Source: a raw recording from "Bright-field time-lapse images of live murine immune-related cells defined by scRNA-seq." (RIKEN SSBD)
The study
The depositors filmed single live mouse cells in bright field, then isolated them with an automated cell picker and profiled them by single-cell RNA sequencing to assign a type. One set covers three cell lines (T cell, leukemia, hematopoietic progenitor); the other covers primary blood CD4+ T, CD8+ T and B cells.

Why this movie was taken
It is one of many similar recordings, collected to pair label-free images of a cell with its sequencing-defined type; it was not chosen for any event. It shows one cell from the three-line mixture (mixture inferred from the file name); which line is unknown. Greyscale transmitted light, one focal plane, Nikon Ti2-E, 20x objective; brightness is optical contrast and depends on focus, not a reporter. 30 frames, 1 min apart, 0 to 29 min. The field is a 32 x 32 µm crop, enlarged 4x to 400 x 400 px (0.08 µm per pixel as shown; original 0.32 µm), with fixed contrast and no frames dropped or averaged. The crop appears re-centred on the cell in each frame, so travel cannot be read. No treatment is recorded; medium, temperature and substrate are unknown.

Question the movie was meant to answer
What do the cell's shape, outline, size and internal texture look like, and do they change over 29 min?

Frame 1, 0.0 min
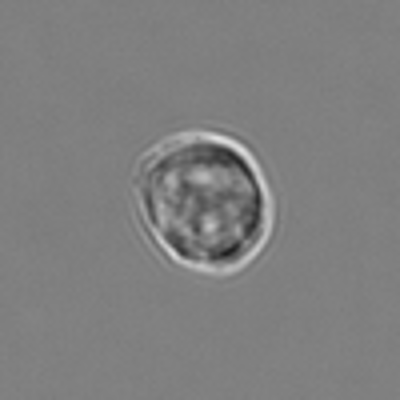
This is a single mouse blood-lineage cell, a T-cell, leukemia or hematopoietic progenitor line, and its shape alone cannot say which. Cells of this kind typically have a large nucleus inside a thin layer of cytoplasm holding mitochondria, vesicles and ribosomes. Beneath the plasma membrane, an actin-myosin cortex pulls the surface toward a sphere, while local actin assembly or weakened membrane-cortex attachment can push out ruffles or blebs. Ion pumps and channels hold volume steady. The recording asks how far this balance shifts in half an hour, before sequencing assigns the cell a type.

At the start the cell is compact and probably alive, about 11 µm across including its bright edge, with a continuous boundary and no sign of swelling or fragmentation. It is not perfectly round: the outline is faintly angular, and on one flank a thin, pale shelf stands out beyond the denser body. That shelf could be a low ruffle, a shallow bleb or a cytoplasmic margin beside an off-centre nucleus; later frames may separate these. The mottled interior reflects refractive differences among chromatin, nucleoli and organelles, but at one focal plane I cannot trace a nuclear envelope. There is no cleavage furrow or recognisable metaphase plate, so nothing indicates division.

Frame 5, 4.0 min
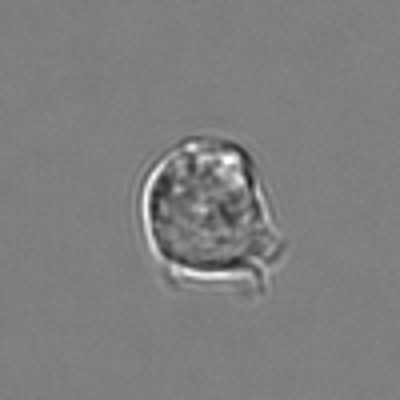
The cell leaves its near-round state and becomes polarised, most abruptly in the last minute. The pale shelf is gone from its original flank by 1 min, when a faint margin lies on the opposite side. This argues against a fixed cytoplasmic margin and fits a short-lived ruffle, though a loosely held cell could also have rolled. The outline then turns angular and by 3 min is elongated with shallow indentations, so cortical tension is probably uneven.

By 4 min the cell has extended thin, pointed processes from one corner, beside a strikingly straight edge. Forming within a minute, they fit actin-driven ruffles or folded lamellae better than smooth, rounded blebs. In that minute the cell also travels about 30 µm relative to the faint static background, toward the corner that now bears the processes, so trailing retraction fibres are unlikely. A model of adhesive, blebbing T cells gives about 12 µm/min (PMC12994749), so medium flow or rolling probably carried this cell. Highly refractile spots, perhaps vesicles or surface folds, gather toward the other end. The main body stays intact without clear swelling, so active remodelling is likelier than lysis; early apoptosis cannot yet be excluded.

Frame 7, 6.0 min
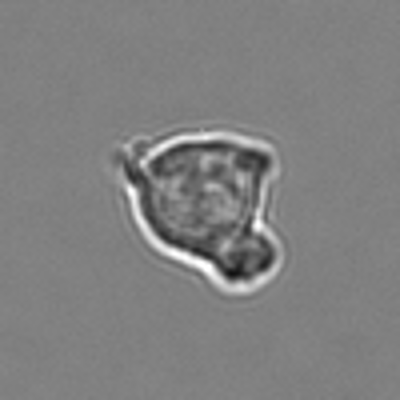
The cell withdraws one set of protrusions and reorganises around a rounded knob, so its polarity is still being rebuilt from minute to minute. By 5 min the thin processes and straight edge are gone, the body is rounder, and a knob about 4 µm across projects from the same region through a slight neck. The knob looks granular, so it probably holds cytoplasm and organelles rather than only clear fluid, as a fresh bleb often would. Over this minute the cell is displaced a further 27 µm or so, on nearly the same course as before and toward the side where the knob stands, so the knob does not begin as a trailing rear.

By 6 min the cell has almost stopped, shifting only about 2.5 µm and now away from the knob. The knob persists and looks broader, while the body becomes angular and a small pointed fold appears at the opposite end. The cell has probably caught on the substrate. In migrating T cells, organelles gather in a myosin-driven rear uropod (PMC13503823); this short step fits that layout, but one small step is weak evidence and a large bleb remains possible. The stronger rim probably includes a focus change, so swelling cannot be inferred. Rapid withdrawal and regrowth make early apoptosis less likely.

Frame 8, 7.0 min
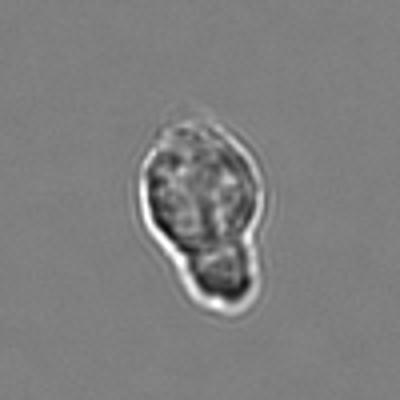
The cell resolves its competing corners into one long axis, taking the "hand-mirror" shape typical of a polarised lymphoid or progenitor cell, but it does so almost on the spot. The angular shoulder and pointed side fold are gone, and the body is now a narrower ovoid, about 10 µm wide. The knob extends straight from it through a broad neck, and at the opposite end a thin, faint fringe replaces the sharp margin.

The knob has now lasted at least two minutes, stays granular and lengthens slightly. Blebs in other cells retract over about 1-2 min (PMC4632591), so a stable, cytoplasm-filled pole such as a uropod becomes likelier, and the fringe is probably thin and actin-rich. Yet the body shifts by less than 1 µm during this minute, so the polarised shape is not yet producing travel and cannot by itself name front and rear. The cell may also have turned. The neck probably marks where cortical tension narrows the cell behind the bulky nucleus; it is not a convincing cleavage furrow.

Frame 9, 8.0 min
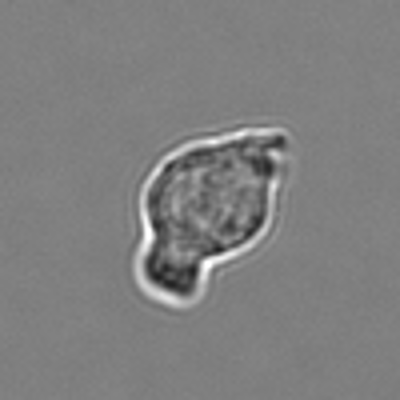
The cell keeps its two-ended polarity but rebuilds the end opposite the knob, swapping the thin fringe for a firmer, forked protrusion. Two short, dense prongs with a notch between them now stand at one corner, the longer about 2-3 µm, and the margin leading to it is drawn nearly straight. Growth within a minute fits local actin assembly folding or bundling the membrane, with cortical tension stretching the flank between the prongs and the body.

The cell shifts by nearly 4 µm in this minute, roughly toward the side that bears the prongs, so the fork may be a working front. The knob has lasted a third minute and stays dense and granular, with a sharper neck, which further favours a contracted pole over a transient bleb. The whole axis has swung by roughly 45°, so the cell may be steering, with its knob swinging behind, or pivoting on a weak attachment. A rounded, finely mottled region now fills the body inside a darker rim; it is probably the nucleus, excluded from the knob, though focus also changed.

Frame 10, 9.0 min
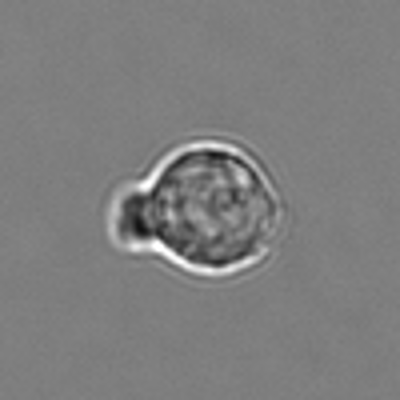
The cell withdraws its forked protrusion and rounds up its body, yet keeps the knob, while it is displaced about 20 µm in a single minute. Both prongs and the taut flank are gone, and the whole cell shortens from about 17 to 14 µm. Actin there probably disassembled while cortical tension pulled the body toward a sphere. The path runs almost 70° away from where the prongs pointed, and nearly parallel to the earlier jump at 3-5 min, so the cell probably lost its hold and was carried rather than crawling behind that fork.

The membrane almost loses its bright edge at a blunt, faint margin that now faces along the path. It is probably thin or sloping there, perhaps a new low lamella; the dense, textured interior argues against rupture. The knob, in its fourth minute, is shorter but still dense and narrow-necked, and it now lies within about 35° of directly behind. It could be a uropod-like rear, or simply the part that trails when a loosely held cell is swept along. Its softer edge could mean it has lifted from the focal plane. The axis swings again, by roughly 55°.

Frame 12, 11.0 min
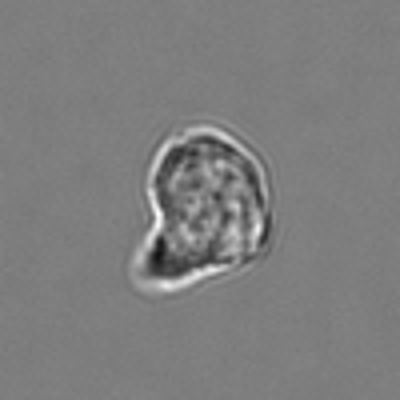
The cell keeps its dense pole but changes how it joins the body, going from a pinched knob to a broad, wedge-shaped tail. At 10 min the body tapers into a crisp, round knob. A minute later the neck has opened and the knob's base merges with the body, along a nearly straight flank on one side and a deep indentation on the other. Cortical contraction has probably relaxed around the neck while staying strong at the indentation, letting cytoplasm run continuously into the tail. The constriction was therefore adjustable, which weakens any remaining case for a cleavage furrow.

The cell is displaced about 17 µm by 10 min on the same course as before, with the knob trailing within about 30°. It moves a further distance of probably about 30 µm by 11 min, a less certain measurement, by which time the dense pole has swung to the side of the path. The pole has lasted about six minutes, so it is no ordinary bleb, but it does not hold a fixed place behind the moving cell.

The body now bends away from the tail, with streaks beside a faint margin at the far end of the straight flank. These are probably membrane folds or a thin lamella on the side facing along the path.

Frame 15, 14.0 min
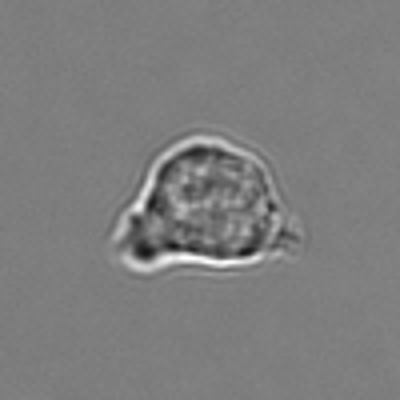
The cell keeps its dense pole for a ninth minute while building and discarding two different protrusions elsewhere. At 12 min the neck narrows again around a lobed, granular knob, and a shallow, dark cap, about 5 µm wide, stands beyond a very bright band at the opposite pole. The cap is probably a thin lamella or a fluid-filled bleb with few organelles; brightness alone cannot separate these. It is gone by 13 min, when the knob swells into a smooth lobe about 6 µm across, probably as cytoplasm shifts through a widened neck.

By 14 min the cell has flattened into a dome, with thin, frayed processes at the corner facing the knob and a taut, slightly concave edge between them. This repeats the pairing seen at 4 and 8 min, so tension is probably carried between the two ends. The cell is meanwhile displaced about 21, 14 and 5 µm in successive minutes on its old course, with the knob lying roughly at right angles to the path in the first two and the cap well off it. That weakens the reading of the knob as a working rear and suggests that much of this travel is passive. Only the frayed processes at 14 min point along the path.

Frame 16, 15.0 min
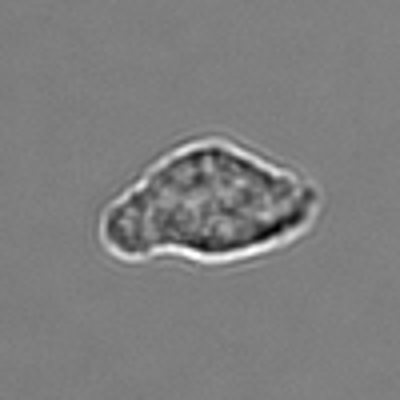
The cell turns its newest protrusion into a broad, tapering end instead of discarding it, and stretches into a spindle with the knob at the other pole. The frayed processes at that corner give way within a minute to a thicker wedge with textured contents and a small, notched tip. Cytoplasm probably flowed in behind an actin-built front, whereas the protrusions at 4 and 8 min were gone a minute later. The cell moves about 14 µm in this minute, almost exactly toward the corner that bore the frayed processes. That fits a front pulling forward, although the course also matches the earlier, probably passive jumps.

The cell lengthens from about 15 to 18 µm and its dome flattens into a low peak, so it is more likely redistributing volume than swelling. The knob persists for a tenth minute, rounded and granular, with the indentation still beside it, which supports a lasting pole. Its very dark spot has gone, probably because it moved in focus. The rounded central region is harder to separate from the rest; the nucleus may be deforming with the body, but its envelope is not visible.

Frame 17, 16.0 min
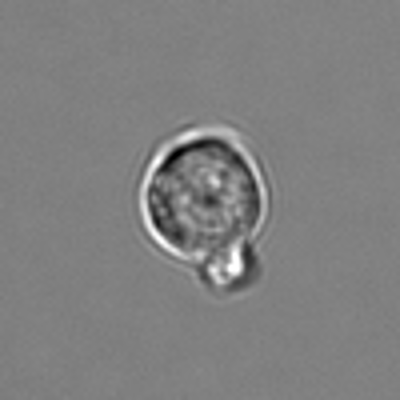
The cell abandons its spindle and rounds up within a minute, leaving a body about 10-11 µm across with one small, dense appendage. It first gains ground, shifting about 8.5 µm in the direction the wedge pointed, so that wedge probably led the move before it was lost. Overall length then stands at about 14 µm instead of 18, and the projected area is about a fifth smaller. Front adhesion or actin support has probably failed, letting cortical tension pull the body toward a taller, rounder shape; area alone does not show loss of volume.

The appendage is about 4-5 µm wide, with very bright centres in a dark surround, the reverse of the earlier knob with its dark core and bright edge. It may therefore lie on the other side of the focal plane, as a lifted lobe would, though gathered membrane folds could also scatter light. It lies roughly midway in angle between the former knob and wedge, so either could have become it, or it may be new, and continuity of the rear is doubtful. Concentric texture in the body may be the nucleus relaxing toward round. The smooth, intact rim argues against lysis; apoptosis is not excluded.

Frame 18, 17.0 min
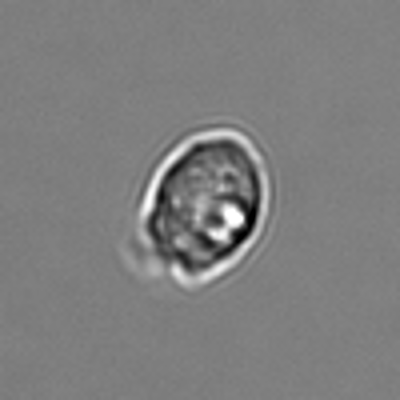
The cell reverses its course while it draws its appendage within the body outline and stretches from near-round into an oval, about 13 by 9.5 µm. After moving steadily one way up to 16 min it now goes back about 4 µm, leaving the former appendage site roughly behind it. A polarity switch or release from whatever carried it could explain this. A pair of very bright spots, one larger, with a dark surround now lies inside the margin on one flank, about 3-4 µm across. It closely resembles the appendage's contents at 16 min, so the same structure has probably swung above or below the body, as a raised uropod could, or been partly pulled in by cortical contraction. A newly formed vacuole or macropinosome is possible, but would not explain the appendage's disappearance as simply.

At one end the firm rim is interrupted by a small indentation, beyond which lies a faint fringe about 3 µm wide. This is probably a new thin lamella or shallow bleb, away from the former appendage site. The rest of the rim is continuous, and the interior stays dense and textured, so leakage through the gap is unlikely.

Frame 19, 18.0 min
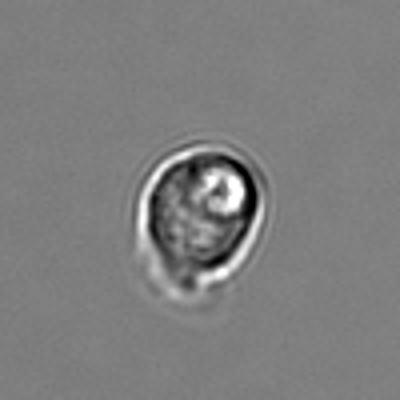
The cell regains a two-ended layout and moves with it, advancing about 5 µm toward the side where the fringe stood at 17 min. That fringe has either filled or been replaced by a short, blunt beak that is continuous with the body and contains a dark granule, so it was probably a working front. Cytoplasm is probably entering behind thin membrane, as at 15 min, while cortical tension rounds the rest into a teardrop about 12.5 by 10.5 µm.

The highly refractile structure lies nearly opposite, on the trailing side. The paired bright spots have become a broken ring about 4 µm across around a dark centre, shifted from the flank toward the rounded pole. A raised uropod-like lobe seen end-on still fits, and its place behind the moving body supports that, but the ring shape makes a vacuole or macropinosome more plausible than I allowed at 17 min. Both poles moved the same way around the cell, the ring farther, so some rolling is likely alongside remodelling. The dense interior and unbroken rim elsewhere give no sign of lysis.

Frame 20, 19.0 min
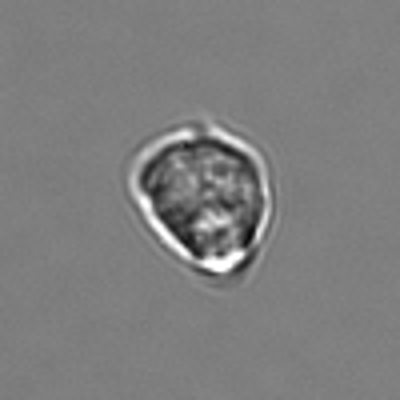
The cell loses its conspicuous ring and takes a broad, blunt-wedge shape, about 11.5 by 12 µm, with a more evenly mottled interior. It advances only about 2 µm, still toward the beak's side. Only a small dark-centred spot remains near the ring's former place, with a few bright patches nearer the tapered pole. Macropinosomes in macrophages take about 10 min to shrink to a fifth of their volume (PMC9203271), so a raised lobe or membrane fold settling back into the body, or turning out of focus, is now somewhat likelier than the vacuole I gave more weight at 18 min. Rapid vacuole fusion or collapse remains possible.

The beak no longer stands out: the tapered pole near it ends in a thick, very bright band with a faint dark cap beyond. This may be the retracted beak folded up, but the dark surround recalls the appendage at 16 min, so the refractile lobe may instead have swung round to this pole. The nearly straight flank beside it suggests cortical tension. A narrow break in the bright rim opposite, with a faint tuft, may be a new ruffle or small notch. The dense interior gives no sign of leakage, and front and rear cannot be told apart from this shape alone.

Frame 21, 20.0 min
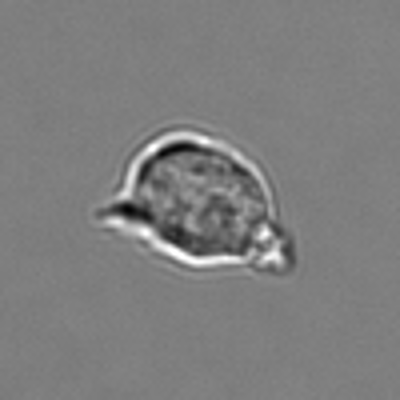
The cell re-polarises within a minute, returning to a dome with a thin, pointed process near one end and a dense knob near the other, about 16 µm overall. In doing so it moves 5 µm toward the small tuft seen at 19 min and directly away from the bright-banded pole. The tuft was therefore probably a front, and the bright band the trailing lobe rather than only a folded beak. The process extends roughly 3 µm and has a sharp dark-bright edge, which fits an actin-built ruffle or folded lamella. It lies far from the tuft, whose rim gap has closed, so it probably formed anew. The flank joining the two ends is drawn tight but gently kinked, as if under uneven cortical tension.

The knob, about 3.5 µm wide, has bright patches in a dark surround, much like the appendage at 16 min, while the bright patches inside the tapered pole have gone. This favours a uropod-like lobe that had been folded against the body over a vacuole, so the rear was probably only hidden at 19 min. A new knob remains possible. The intact rim and densely mottled body give no sign of lysis.

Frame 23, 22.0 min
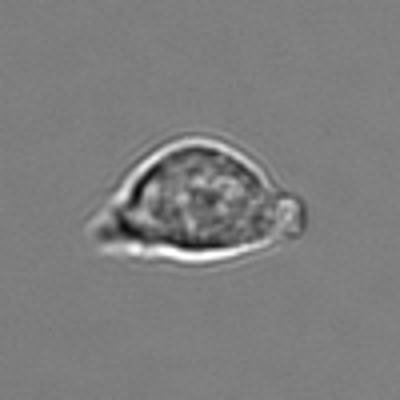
The cell withdraws its pointed process and then rebuilds a broader front at nearly the same end, while the knob stays opposite throughout. At 21 min the body pulls in to about 11.5 by 10 µm and shifts less than 1 µm, leaving only a faint, bulging gap in the rim where the process had been. A minute later that end is a layered, notched wedge, the cell spans almost 18 µm, and its body has moved about 5 µm toward the gap and away from the knob. Actin support probably collapsed and reassembled there, with cytoplasm following the new front. Earlier fronts often re-formed elsewhere, so the cell may now be holding its polarity longer, though one cycle is weak evidence.

The knob first looks rounder and granular behind a partial neck, then smaller, about 2.5 by 3.5 µm, as the body tapers into it. Some contents may have moved forward, or the knob may have tilted. Its persistence directly behind the advancing body strengthens the uropod reading from 20 min. The continuous cycling and dense interior make ongoing apoptosis unlikely.

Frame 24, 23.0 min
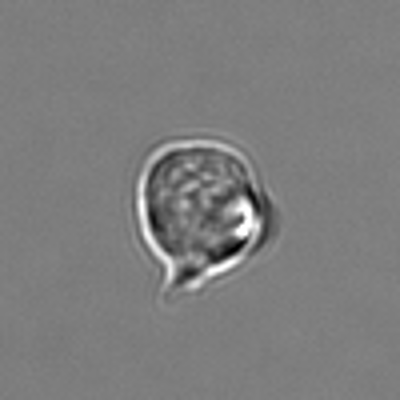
The cell gives up its stretched, two-ended shape within a minute and contracts into a teardrop, shortening from almost 18 to about 13 µm. Its body has moved about 8.5 µm, close to the direction in which the wedge pointed, so the wedge served as a front and the body caught up with it. The broad, layered wedge is replaced by a narrow beak about 2-3 µm long with a faint tip, a remnant or a new small ruffle. Cortical tension has probably rounded the rest as the rear was drawn in or front support faded.

The projecting knob is gone, and a very bright, C-shaped structure about 3.5 µm across now lies inside the margin on that same side, with a faint dark cap beyond. This repeats the change from 16 to 17 min and fits a uropod-like lobe drawn in or tilted over the body, though a vacuole remains possible. The beak sits roughly 45° from the former wedge while the knob's side barely moves, so simple rolling is unlikely. The front shifts its place from minute to minute, but the rear holds its side.

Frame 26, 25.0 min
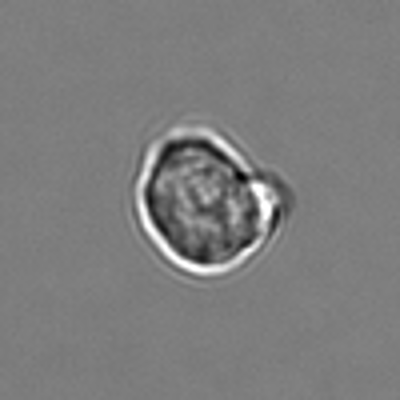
The cell briefly erases both poles, then restores asymmetry on the side that held the refractile structure. By 24 min the beak is fully withdrawn, the body is nearly round, about 11-12 µm across, and it has shifted less than 2 µm. Cortical tension has probably overtaken a front that lost its actin support, and travel nearly stops with it. Its diameter is close to that at the start, which gives no sign of lasting swelling or shrinkage.

Only a bright granule inside the margin and a faint bulge, almost opposite beyond the rim, break the symmetry at 24 min. A minute later a bright crescent about 4 µm long, with a dark cap beyond it, stands near the 23 min site, while the adjoining flank is drawn straight toward a blunt corner. The cell has moved nearly 4 µm directly away from the crescent, which fits a trailing lobe. A uropod-like lobe that tucked under or over the body and re-emerged explains this more simply than a vacuole, but a bright band with a dark cap also stood opposite the knob at 12 min, so this appearance is not unique to a rear. The blunt corner lies near the earlier bulge and could be a new front, but no thin process has formed there.

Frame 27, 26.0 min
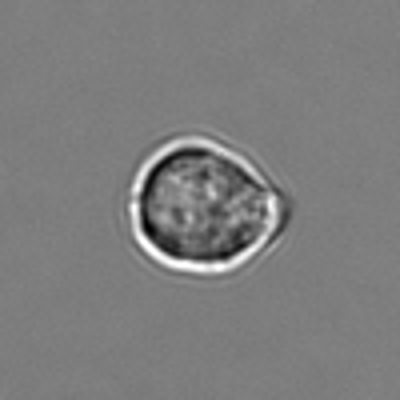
The cell merges its refractile pole with the body, becoming a simple teardrop about 12 by 11 µm, plus a small dark cap at the tip. The thick crescent thins to an ordinary bright rim, and the body now tapers into that side with fine granular texture reaching the tip. Cytoplasm and small organelles have probably moved into the base of the lobe as its neck widened, much as at 11 min, or a tilted lobe has settled level with the body. Either fits a uropod-like lobe better than a vacuole, though a vacuole could also have collapsed.

The blunt corner has rounded away within a minute, but the cell has moved nearly 4 µm in the direction that corner faced. It was therefore probably a low, short-lived front that the body has already caught up with. Cortical tension then smoothed that side, leaving only a tiny rim notch opposite the taper. The path runs sideways to the taper rather than straight away from it, so the tapered pole is not leading and still fits a rear swinging behind a turn. The continuous rim and similar overall size give no sign of swelling or lysis.

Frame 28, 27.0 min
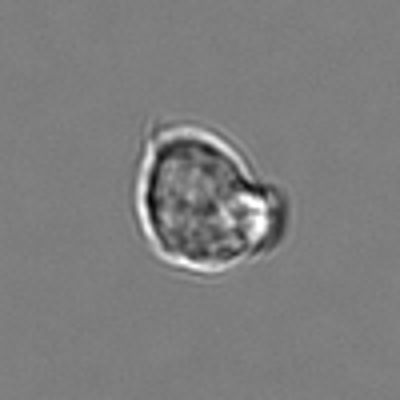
The cell re-forms its refractile lobe at the tapered pole within a minute, so the merging at 26 min was temporary. The small dark cap is now a broad crescent about 6 µm long and 2 µm thick, backed by a very bright, irregular band. A sharp indentation divides it from one flank, while the other side still runs into the body. Cortical contraction has probably pinched the lobe's base on one side, or the lobe has tilted out of focus. The cell moves about 4 µm, away from the lobe within some 40°, so the lobe trails again. Its return at the same site favours a recurrent uropod-like pole over a vacuole, though a broad ruffle or bleb would look similar.

Roughly 130° around the margin, on the side facing along the path, the rim is offset at a small break with a faint, thin spur about 1-2 µm long. This is probably a new ruffle or membrane fold at a modest front; it lies about 55° from the earlier rim notch, so continuity is uncertain. The body stays densely textured, with overall size little changed.

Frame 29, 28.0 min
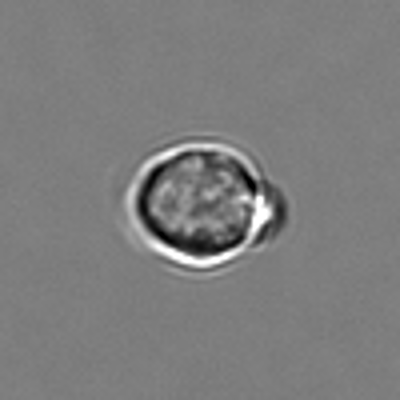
The cell rounds its main body while keeping the refractile lobe at the same pole, so the lobe again outlasts activity elsewhere. The teardrop becomes a smooth oval, about 10.5 by 10 µm without the lobe, and the small spur is gone with its rim break closed. The cell shifts only about 2 µm, roughly toward the side that bore the spur. The spur was therefore a brief ruffle or fold that led little advance before cortical tension smoothed the surface.

The lobe remains a dark cap about 5.5 µm across and 2 µm thick, but its margin now meets the body at a notch on both sides. The bright material that reached into the body is reduced to a narrow band at the junction. Contraction has probably narrowed the lobe's base all round, favouring a uropod-like rear over a vacuole, though a persistent bleb or tilted fold remains possible. The thicker dark rim around the mottled interior probably includes a focus change, so a nuclear boundary cannot be inferred. Nothing suggests swelling or lysis.

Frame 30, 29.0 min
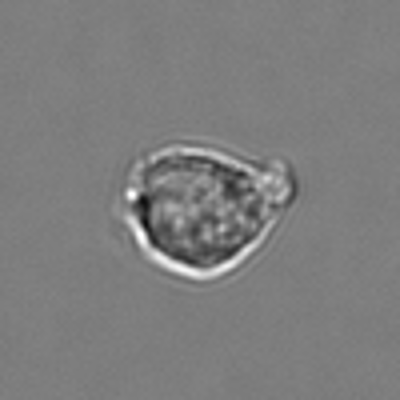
The cell becomes two-ended again, drawing its body into a wedge that leads into the lobe while its surface reorganises at the opposite pole. It moves about 3.5 µm almost directly away from the lobe, so front and rear match the travel. The lobe, now about 3 by 4 µm, has lost its dark cap and very bright band and shows granular contents that run into the body through a wider base. It has probably come level with the focal plane, so the narrowing I inferred at 28 min was either brief or partly optical. Its resemblance to the knobs at 5 and 21 min favours an organelle-bearing, uropod-like rear over a vacuole.

Opposite the lobe, on the leading side, the firm rim gives way to a thin, pale margin with a bright spot under 1 µm across, probably a new ruffle or lamella. Straighter flanks suggest renewed cortical tension.

Since 16 min the cell has covered about 50 µm of path at roughly 4 µm/min and ended about 34 µm from where it turned, with its lobe mostly trailing. There is no evident net swelling, division or lysis. That fits a live, crawling cell, but cannot identify its line.

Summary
A blood-lineage cell's shape reflects a contest between its actin-myosin cortex, which pulls the surface toward a sphere, and local actin assembly, which pushes it out. In this cell the balance shifted from minute to minute. It began nearly round (0 min), extended thin processes by 4 min and formed a granular knob at 5 min. By 7 min it had a hand-mirror shape, almost without moving. The knob persisted to about 15 min while protrusions elsewhere came and went, including the fork at 8 min, withdrawn by 9 min. Each frame is centred on the cell, but the faint static background shows its travel. Between 3 and 16 min it made jumps of about 9-30 µm per minute, mostly on one course and often sideways to the knob. It stretched to about 18 µm at 15 min, rounded with a small appendage at 16 min, and then reversed. From 16 to 29 min it moved at about 4 µm/min, with a refractile lobe mostly behind it (hidden within the outline at 17-18 and 23 min, projecting at 20-22 and 25-29 min) and brief protrusions ahead. The late lobe is probably a uropod-like rear held by myosin and the protrusions actin-driven fronts, but neither was labelled.

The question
The movie answers the question partly: clearly for shape and outline, less so for size and texture. Shape changes repeatedly, from near-round (0, 24 min) to a knobbed body (9 min), oval (17 min), beaked teardrop (23 min) and wedge with lobe (29 min). The outline stays largely continuous, with brief faint gaps where thin membrane probably protrudes (9, 17 min). The compact body is about 11-12 µm across at both 0 and 24 min and overall length reaches about 18 µm at 15 and 22 min, without evident net swelling; volume cannot be measured from one plane. The interior stays dense and mottled. Bright structures at 17 and 23 min are real contrast changes, but focus and tilt prevent firm identification. Cell type remains unknown.

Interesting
1. Travel has two regimes. The early jumps share one course whatever the knob's direction, and a progenitor cell recorded on another plate drifts the same way, while a T cell on this cell's own plate stays put. Passive carriage of a loosely attached cell is therefore likelier than crawling, with moderate confidence; brief pulling by fronts may contribute at 14-16 min. After 16 min the cell goes against that drift. Tracking cells together with inert beads, on ICAM-1-coated and non-adhesive surfaces, would test this.

2. After 16 min the cell mostly moves away from the lobe and toward its newest protrusion, clearly at 18, 20, 22 and 29 min. I am fairly confident that this pairs a lasting rear with short-lived fronts. Whether this rear is the knob of 5-15 min is doubtful: the knob was dark with a bright edge, the later lobe bright with a dark edge, and a similar dark cap stood opposite the knob at 12 min. Polarity may have been rebuilt at about 16 min. Imaging myosin, phosphorylated ERM proteins and mitochondria, with ROCK inhibition, would test it.

3. The refractile structure appears inside the outline at 17-18 and 23 min, then a lobe stands out on the trailing side by 20 and 25 min. A lobe tilting over the body is likelier than a vacuole or macropinosome, with moderate confidence. Fast z-stacks with a membrane dye and fluorescent dextran would separate them.

